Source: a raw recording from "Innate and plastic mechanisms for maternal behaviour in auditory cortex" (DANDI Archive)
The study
Mouse pups away from the nest emit ultrasonic distress calls, and virgin females can learn to retrieve them while co-housed with a mother and litter. The authors imaged calcium in excitatory or inhibitory neurons of the auditory cortex of female mice during tones, pup calls and calls morphed to be faster or slower, to ask how much of the sensitivity to calls is innate and how experience and oxytocin shape it.

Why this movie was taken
It is one of many recordings made before and after co-housing. Mouse NV106 (C57BL/6), a co-housed virgin female, was imaged in vivo 24 h after she first retrieved pups. Two-photon imaging of a calcium indicator (type not recorded) in inhibitory neurons; a cell brightens as calcium rises with firing. Prototypical calls (with the most common interval between syllables; j5b and j6b in the session name) and a non-prototypical call (j1a) were played; sound times are not stored. One grey panel, 228 frames, about 0.26 s apart, 0 to 58.11 s, an excerpt from raw frames 848-1081 of 1220. A 7-frame running mean (1.8 s) blurs fast changes; smoothed, fixed contrast, no motion or bleaching correction. Fine flickering grain is photon noise. Scale not recorded; orientation may be rotated or mirrored.

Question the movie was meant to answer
Do inhibitory neurons in the auditory cortex change brightness while pup calls are played, which ones, and do responses differ between prototypical and non-prototypical calls?

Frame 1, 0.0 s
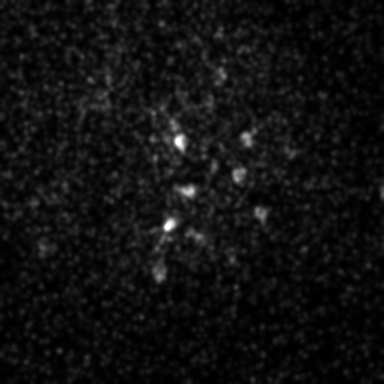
Inhibitory neurons of the auditory cortex sit sparsely among excitatory cells that carry no indicator here, so only about ten cell bodies stand out from a dim background of neurites and photon noise. In other work, cortical interneurons make up roughly a fifth of neurons. They release GABA onto excitatory cells and one another, shaping the gain and timing of sound responses. When they fire, calcium enters through voltage-gated channels and the indicator brightens, then fades over about a second or longer as calcium is cleared. This female has just learned to retrieve pups, and the recording asks which of her interneurons respond to calls, and whether syllable timing matters.

At this moment two compact somata are by far the brightest, one with processes running toward a dimmer neighbour and one tapering, with a beaded process nearby. An elongated cell between them is intermediate, and the others are fainter. At least one has a dimmer centre, probably because the indicator is largely kept out of the nucleus. A single frame cannot separate recent firing from high resting calcium, stronger expression or better focus, so this is a baseline: the evidence for activity will be cells that change relative to themselves and their neighbours.

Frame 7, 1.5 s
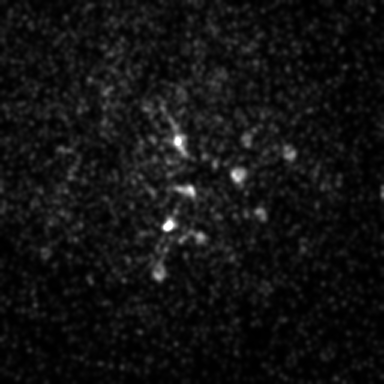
Two interneurons raise their signal while a neighbour loses its own, so the cells are changing individually rather than brightening as a group. The round cell gains about two thirds over its starting level, and a soma on the edge of the cluster, barely detectable at first, becomes nearly three times brighter. Meanwhile the round cell's upper neighbour, with the short beaded neurite, falls to about half. The two brightest somata stay level.

Firing in the first two with reduced firing in the third would fit, since interneurons also inhibit one another, though nothing here shows that one cell acts on another. A small axial movement of the brain could also raise some cells and lower others. The tapering cell's longer process and the clearer arm of the small cell do not decide it: so few photons are collected that outlines and fine branches vary this much by chance, and each chance pattern lasts as long as the 1.8 s average. The field hardly moves sideways. A decay back to baseline in the brightened cells would favour calcium; with no sound times, I cannot link this to a call.

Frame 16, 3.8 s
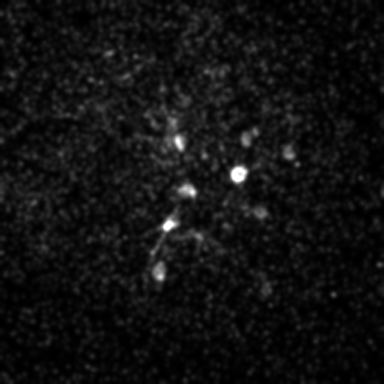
The round interneuron now shows a strong calcium rise. Its signal climbs almost steadily from the start, a little faster after about 3 s, and by 3.8 s is roughly three times its first level and brighter than the two somata that led at the start. The cytoplasm is so bright that much of it reaches the top of the display range, so the real peak is higher than it looks; the slightly darker middle fits an indicator largely kept out of the nucleus. A climb this long, through 3.8 s, suggests repeated or sustained firing rather than one spike, although the smoothing stretches it.

No other cell follows the same course. The edge soma peaks near 2.5 s and is already falling, the elongated cell has a modest peak near 3 s, the lower soma stays level and the tapering cell dims a little. This is therefore not a general gain in brightness. Changes in the processes of the tapering cell and the small neighbour are within what sparse photons produce, so they say little about movement.

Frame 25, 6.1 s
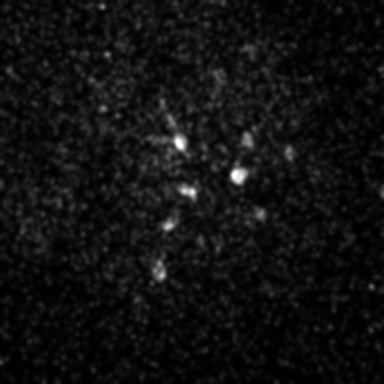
The round interneuron reaches its calcium peak near 4.1-4.6 s and then begins to recover. Its signal stays within a tenth of the peak for only about 1.5 s, less than the smoothing window, and by 6.1 s it has lost about a quarter of the rise. The centre of the soma still sits near the top of the display range, which makes the fall look smaller than it is. This shape fits a bout of firing that has slowed, with calcium then being pumped out and buffered. It does not require a long plateau.

The lower soma loses about half its signal between 4.6 and 6.1 s, and its neurite toward the lowest cell fades with it. Soma and neurite falling together is what declining calcium throughout the cell would do; the cell moving slightly out of focus could look similar. The tapering cell brightens by a smaller amount. Its fine processes become clearer, but such thin structures carry too few photons here for that to show a shift of the imaging plane.

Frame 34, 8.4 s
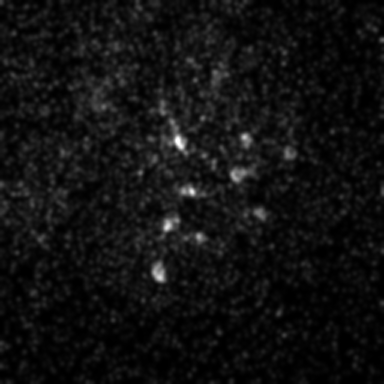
The round interneuron clears most of its calcium signal, which is the best evidence so far that it really fired. It falls without a pause, passes half of its peak height near 7.2 s and by 8.4 s is only slightly above its first level. From half-height on the way up to half-height on the way down, the event lasts about 5.6 s. Its outline changes no more than photon noise would make it, while its signal drops more than twofold, so a smooth rise and fall in calcium is the simplest account. The 1.8 s averaging and an unrecorded indicator prevent a true decay time.

Other cells do not share this fall. The small cell beside the lower soma re-emerges, the lower soma recovers slightly and the lowest soma brightens by about a third, while the tapering cell has a small peak near 7 s. Each could reflect modest firing. Soma signals are less sensitive than fine branches to a shift of a few micrometres (PMC7318612), but with one plane a focus contribution to these smaller changes cannot be ruled out.

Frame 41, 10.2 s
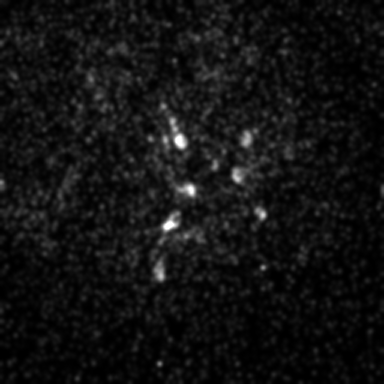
The lower interneuron regains a strong calcium signal, rising by almost half from 8.4 to 10.2 s and nearly doubling its low near 6 s. Its neurite toward the lowest cell brightens over the same seconds. Calcium entering soma and neurite together during firing would do this.

The round interneuron shows no convincing second rise: it lifts slightly near 9.5 s, by about as much as photon noise allows, and returns to its 8.4 s level. A side process appears on it around 9.7 s. The round cell's upper neighbour brightens from 8.4 to 10 s, and the elongated cell rises by about a third, while the tapering cell gains only a little.

Shared input could raise several interneurons at once, and so could a slight refocusing. Beads along the tapering cell's process and the pointed outline of the lowest soma do not help choose, because sparse photons break up thin neurites and soma edges in this way. The lowest soma dims after about 9.5 s.

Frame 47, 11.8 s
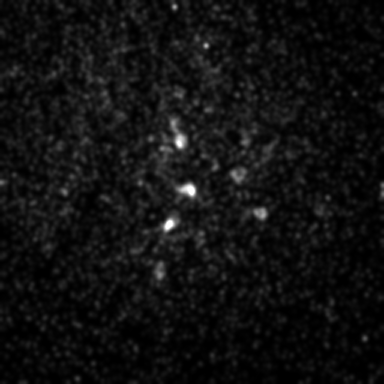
The elongated interneuron reaches a probable calcium rise while the round cell's upper neighbour rapidly loses signal. The elongated cell has roughly doubled since about 8 s, most of it before 11.5 s, and now holds. Its bright end and tapering side brighten together, as firing would do, and its outline varies no more than photon noise predicts. A later fall would complete the case.

The upper neighbour drops to about a quarter of its 10 s level in less than 2 s, as fast as the averaging can show. Calcium clearing after brief firing would fit; so would that cell slipping out of focus, though most of its neighbours are only moderately affected.

The round interneuron keeps declining and is now dimmer than at the start, so its signal had not fully returned to rest at 8.4-10.2 s. The faint ring around a dark centre is expected of cytoplasmic indicator. The lower and tapering somata dim modestly from their recent highs.

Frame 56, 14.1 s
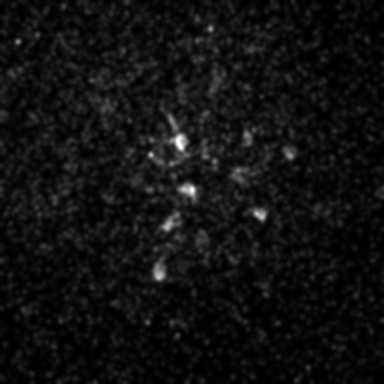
The elongated interneuron gives back much of its raised signal, completing a probable calcium rise and fall. It stays high to about 12.5 s and is roughly a quarter dimmer by 14.1 s. Its outline varies by chance about as much as this, so the changed shape is no reason to reject calcium clearance, but the fall itself is only about twice the expected photon noise. The lower soma dims gradually over the same period after its peak near 10.5 s.

Two other cells turn upward. The edge soma, almost undetectable at 11.8 s, emerges again, and the lowest soma nearly doubles. As these gain while the elongated and lower cells lose, interneurons are probably active at different times, although a tilt or small axial shift could also favour one side of the field.

A curved, beaded neurite shows below the tapering cell by 13.8 s, more clearly than photon noise usually allows. It may be an axon with varicosities, but its parent cell cannot be traced. The round interneuron remains low.

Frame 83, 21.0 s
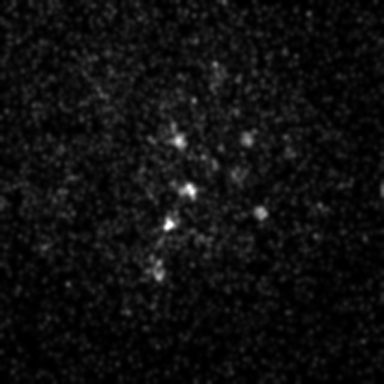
The lowest interneuron has a brief, probable calcium rise. Its signal climbs to about two and a half times its 12 s level by 15.4-16 s and falls back by 17.7 s. The crescent around a dark gap fits cytoplasm beside a nucleus, and the soma keeps its size as it dims, as clearance after firing would leave it. The edge soma rises and falls at nearly the same time, so shared input or a small focus change remains possible.

The lower soma then doubles, mainly between 17.7 and 20 s, and its neurite toward the lowest cell brightens with it. The tapering cell is still at its own high near 19 s during most of this climb and falls only afterwards, so the two do not strictly alternate. Firing in both, with the tapering cell's stopping first, is enough to explain the sequence.

The compact soma beyond the round interneuron also stays brighter than it was early on. The round interneuron stays faint apart from a slight lift near 19 s that is within noise.

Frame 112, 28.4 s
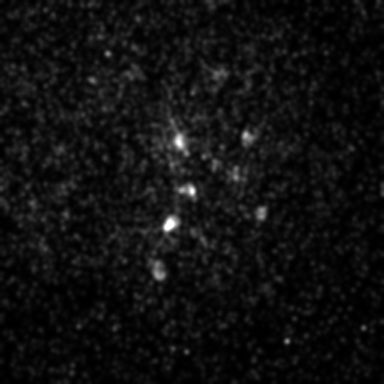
The tapering interneuron has its clearest calcium rise so far. From a low near 21.8 s it more than doubles, reaching its peak at about 25.6-26 s rather than at 23.6 s, and falls by almost a third by 28 s. Its long process is brighter through much of the climb and fades with the later fall. Calcium entering and leaving the whole cell would do this, although the process shows before the soma and is too thin to time precisely.

The compact soma beyond the round interneuron peaks near 23 s and loses about two thirds of its signal by 26 s, recovering partly afterwards. The round cell's upper neighbour also brightens, to about 24.5 s. Shared sound-driven input could raise them together, but their falls come at different times.

The lower soma has a short peak near 23.6 s and then climbs strongly after 26 s, while the edge soma becomes almost undetectable. The compact soma's ragged form at its dimmest is what few photons would give. The round interneuron shows no second rise.

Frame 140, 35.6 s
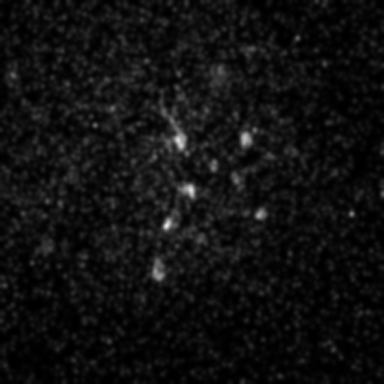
The lower interneuron reaches its highest signal of the movie so far, near 30 s, and then loses more than half of it by 35.6 s. The rise began after 26 s and the fall is gradual, as slow calcium clearance or firing that tapers off would produce. Its neurite toward the lowest cell stays visible through most of the fall. The small cell beside it brightens over the same period, peaking near 30.5 s, so that structure may share its input or be part of its own branches.

The tapering cell also peaks near 30 s but drops much faster, by about two fifths in some 2.5 s, and then stays moderate. Its process disappears around 33 s and is back by 35.6 s without a matching rise in the soma; photon noise makes such a thin structure an unreliable gauge of focus.

The round interneuron's upper neighbour gains about half between 29 and 32 s and holds near that level, which higher firing or slow refocusing could cause. The round cell stays low.

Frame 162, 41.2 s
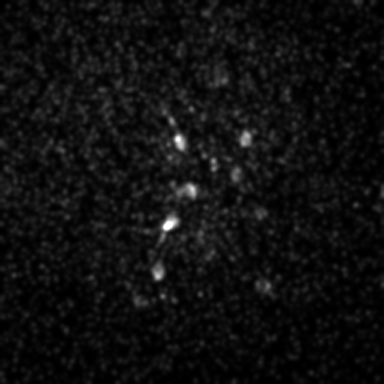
The tapering interneuron probably has another calcium rise, followed about a second later by one in the lower soma. The tapering cell climbs by half from 37.5 s, peaks at 39-40 s and falls by 41.2 s, and its main and side processes are clearest near the peak. Calcium entering soma and dendrites together would do this.

The lower soma stays low until 38.4 s, then more than doubles by 41 s. This is its fourth such rise at roughly ten-second spacing, after peaks near 10.8, 20.2 and 30.0 s. Regular recurrence is hard to explain by chance drift and would fit a sound repeated at a fixed interval, but the playback schedule is unknown and a weaker peak near 23.6 s falls outside the pattern.

An outlying soma beyond the upper neighbour brightens near 39 s and fades by 40.7 s, and another below the compact soma emerges near 41 s. Brief firing could do this, or a slight focus change. The round cell shows no second rise.

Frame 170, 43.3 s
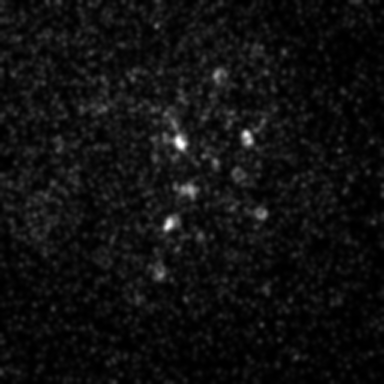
The lower interneuron loses about a third of its signal, which is this interval's clearest change and fits calcium being cleared after the rise that peaked near 41 s. Its neurite fades with the soma, as a fall throughout the cell would give. The outlying soma below the compact cell also dims.

The tapering cell dips to about 42 s and then recovers, so renewed firing is possible. The elongated cell slowly dims. The round interneuron's upper neighbour looks slightly brighter and shows a fine process, but its signal gains less than photon noise would, so no calcium rise can be claimed.

The round, compact and outlying somata briefly look like rings. In faint cells with few photons a broken outline readily looks like a ring, so their appearing together does not establish that the plane moved to the middle of their nuclei. The round cell stays low, with no second rise.

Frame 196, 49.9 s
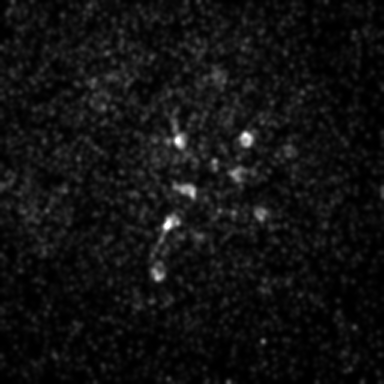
The round interneuron's upper neighbour begins a steep calcium rise just as the round cell brightens again. The upper neighbour first dims by more than half to 48.4 s, then triples by 49.9 s. The round cell, quiet since about 12 s, more than doubles over the same last seconds, though it remains far below its first event. Shared input could drive both; a small shift in focus is the main alternative.

The compact soma climbs from 44 s and particularly after 46 s to a peak at 47-48.5 s, then falls by two fifths, so its probable rise comes earlier. The tapering cell stays high to about 47 s and then declines.

The lower soma brightens again, by roughly half since 48.4 s, and its neurite toward the lowest cell stands out with it. This is its fifth rise at about ten-second spacing, which strengthens the case for a repeated drive, perhaps the played calls. The tapering cell is falling as the lower soma rises, but the two have no consistent opposite relation across the earlier rises.

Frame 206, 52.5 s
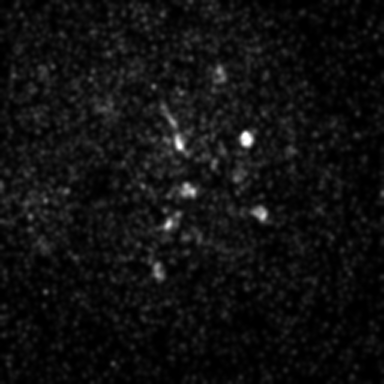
The round interneuron's upper neighbour reaches a large calcium peak, the second very strong event after the round cell's. Its signal is about twice its usual level, peaks near 51.2 s and stays within a tenth of that to about 52.5 s. It looks like a bright, solid soma partly because its centre reaches the top of the display range, so a filled centre does not show that the plane left the nucleus. Sustained firing or slow clearance would fit.

The round cell completes a small second rise, peaking near 50.5 s at about twice its level before and after, and is back down by 52.3 s. The edge soma and the elongated cell also peak near 51-51.5 s. Four cells rising within about two seconds suggests shared input, or a slight axial shift that favoured these cells; the upper neighbour's event is too large and outlasts the others, so movement alone is unlikely there.

The lower soma peaks near 50.2 s and falls by about two fifths. The compact soma recovers as the edge soma fades.

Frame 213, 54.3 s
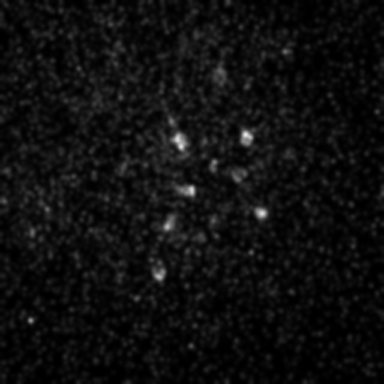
The round interneuron's upper neighbour now clears its calcium, which makes its event a clear rise and fall. Its signal drops from about 52.5 s, passes half of its rise near 53.5 s and by 54.3 s is close to the level it usually holds. As the cytoplasm falls below the top of the display range, the soma looks uneven again; this is expected of a dimming cell and does not show the plane moving back toward the nucleus. The fall is faster than the round cell's early recovery, although both are blurred by the averaging.

The compact soma peaks near 53 s and starts to fall, so its brightening overlaps the upper neighbour's decline rather than its rise. The lower soma dims a little further. The tapering cell stays moderate while its process fades to a stub, a change that photon noise alone can give. The round interneuron remains low after its small second rise.

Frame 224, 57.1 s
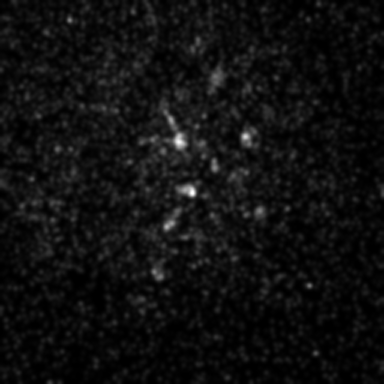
The tapering interneuron turns from a fall to a rise, a possible new bout of firing. Its soma loses about a third by 55.8 s, one of its lowest levels in the movie, then regains that loss by 57.1 s. The long process is already clear by about 56.3 s and brightens with the soma, as calcium entering both would do. Averaging blurs the start, and no decay is visible yet.

The round interneuron's upper neighbour keeps fading to about 56.5 s and ends slightly below its usual level, as continued clearance after its strong event would leave it. The compact soma loses about half its signal over the same seconds. Falling calcium in both is likely, though a focus change could add to it.

The lower and elongated cells change little, and the arm and downward extension they seem to grow are within photon noise. The round cell stays low and patchy.

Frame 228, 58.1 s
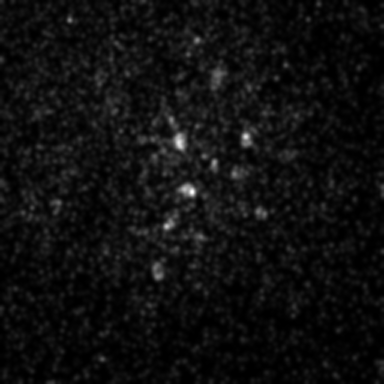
The tapering interneuron brightens a little further to about 57.6 s and then dips as the movie ends, its long process fading with it. Slowing calcium entry could begin this way, but the dip is shorter than the averaging window and no full decay is recorded, so the rise remains probable and its end unresolved. The other cells do not change beyond photon noise; the oval ring, domed outline and shortened arm seen here need no movement of the brain to explain them.

The round cell's early event remains the best evidence of firing, followed by the upper neighbour's near 51 s. The lower soma's repeated rises, about ten seconds apart, the tapering cell's near 26 and 39-40 s and the lowest cell's near 16 s come next. Interneurons therefore probably fire at different times. The lower soma is the best candidate for following a repeated sound, but without sound times neither a call response nor a preference for prototypical calls can be established.

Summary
Cortical interneurons release GABA onto excitatory cells and one another, shaping how strongly and when sounds drive the cortex. Their firing lets calcium in, so the indicator brightens, then dims as calcium is cleared. About ten scattered interneurons are visible here, and their likely calcium rises come mostly at different times.

The round interneuron triples its signal by about 4.1 s, starts to fall near 5 s, is at half-height by 7.2 s and continues down to about 12 s. A much smaller second rise peaks near 50.5 s. Its upper neighbour peaks at 51.2 s, about twice its usual level, and recovers by about 55 s. The lower soma rises repeatedly, with peaks near 10.8, 20.2, 30.0, 41.0 and 50.2 s. The tapering cell rises to peaks near 26 and 39-40 s, among others, and the lowest cell has one near 16 s.

Soma outlines and fine neurites flicker throughout, but no more than a motionless scene with this few photons would. Cells also do not return to the same outlines together, and the field barely moves sideways. The outlines therefore give no evidence of large back-and-forth axial movement. A small shift could still contribute to the weaker brightness changes.

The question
The movie answers this partly. Some interneurons very probably change calcium during the recording. The strongest cases are the round cell (0-8.4 s) and its upper neighbour (48.4-55 s), whose changes far exceed photon noise. The lower soma is next: its signal changes two- to threefold and its neurite brightens with it. The tapering, elongated, compact and lowest cells also change beyond noise, with less certain causes.

Whether calls caused these changes is not established. The lower soma's ten-second spacing is suggestive: in another female of this dataset, hearing pitch-shifted calls, one inhibitory neuron rises five times about ten seconds apart. But that is a comparison between recordings, the pattern here rests on five rises in one of ten cells, and sound times are missing. Spontaneous firing, arousal or the animal's movement could produce the same rises. Whether prototypical and non-prototypical calls differ is not answered at all, because no rise can be assigned to a call type. Lack of a visible response in a cell does not show that it ignores calls.

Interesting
1. The round interneuron's early event lasts about 5.6 s at half-height, but stays near its peak for only about 1.5 s. This could be a bout of firing followed by slow clearance, or repeated input that fades. I am confident in the long event, not its cause; the averaging and display ceiling blur its peak. Unsmoothed imaging with cell-attached recording would separate these.

2. The lower soma may follow a stimulus repeated every ten seconds or so. I have low to moderate confidence, since ten cells were compared and one weaker peak, near 23.6 s, falls outside the pattern. Aligning the full recording to logged call times and types would test both call response and preference. The tapering and lower cells, which sometimes change in opposite directions, show no consistent alternation, so mutual inhibition is not supported here.

3. Near 50-51.5 s the round cell, its upper neighbour, the edge soma and the elongated cell peak within about two seconds. Shared input is possible, and so is a small focus shift. Volumetric imaging with a calcium-insensitive structural marker would decide.

4. The lower soma's neurite runs toward the lowest cell, clearly at 49.9 s, and its signal follows its own soma. It could be a dendrite passing by or an axon contacting that cell; a connection is only a guess. A high-resolution stack, synaptic labelling or paired recording could decide.

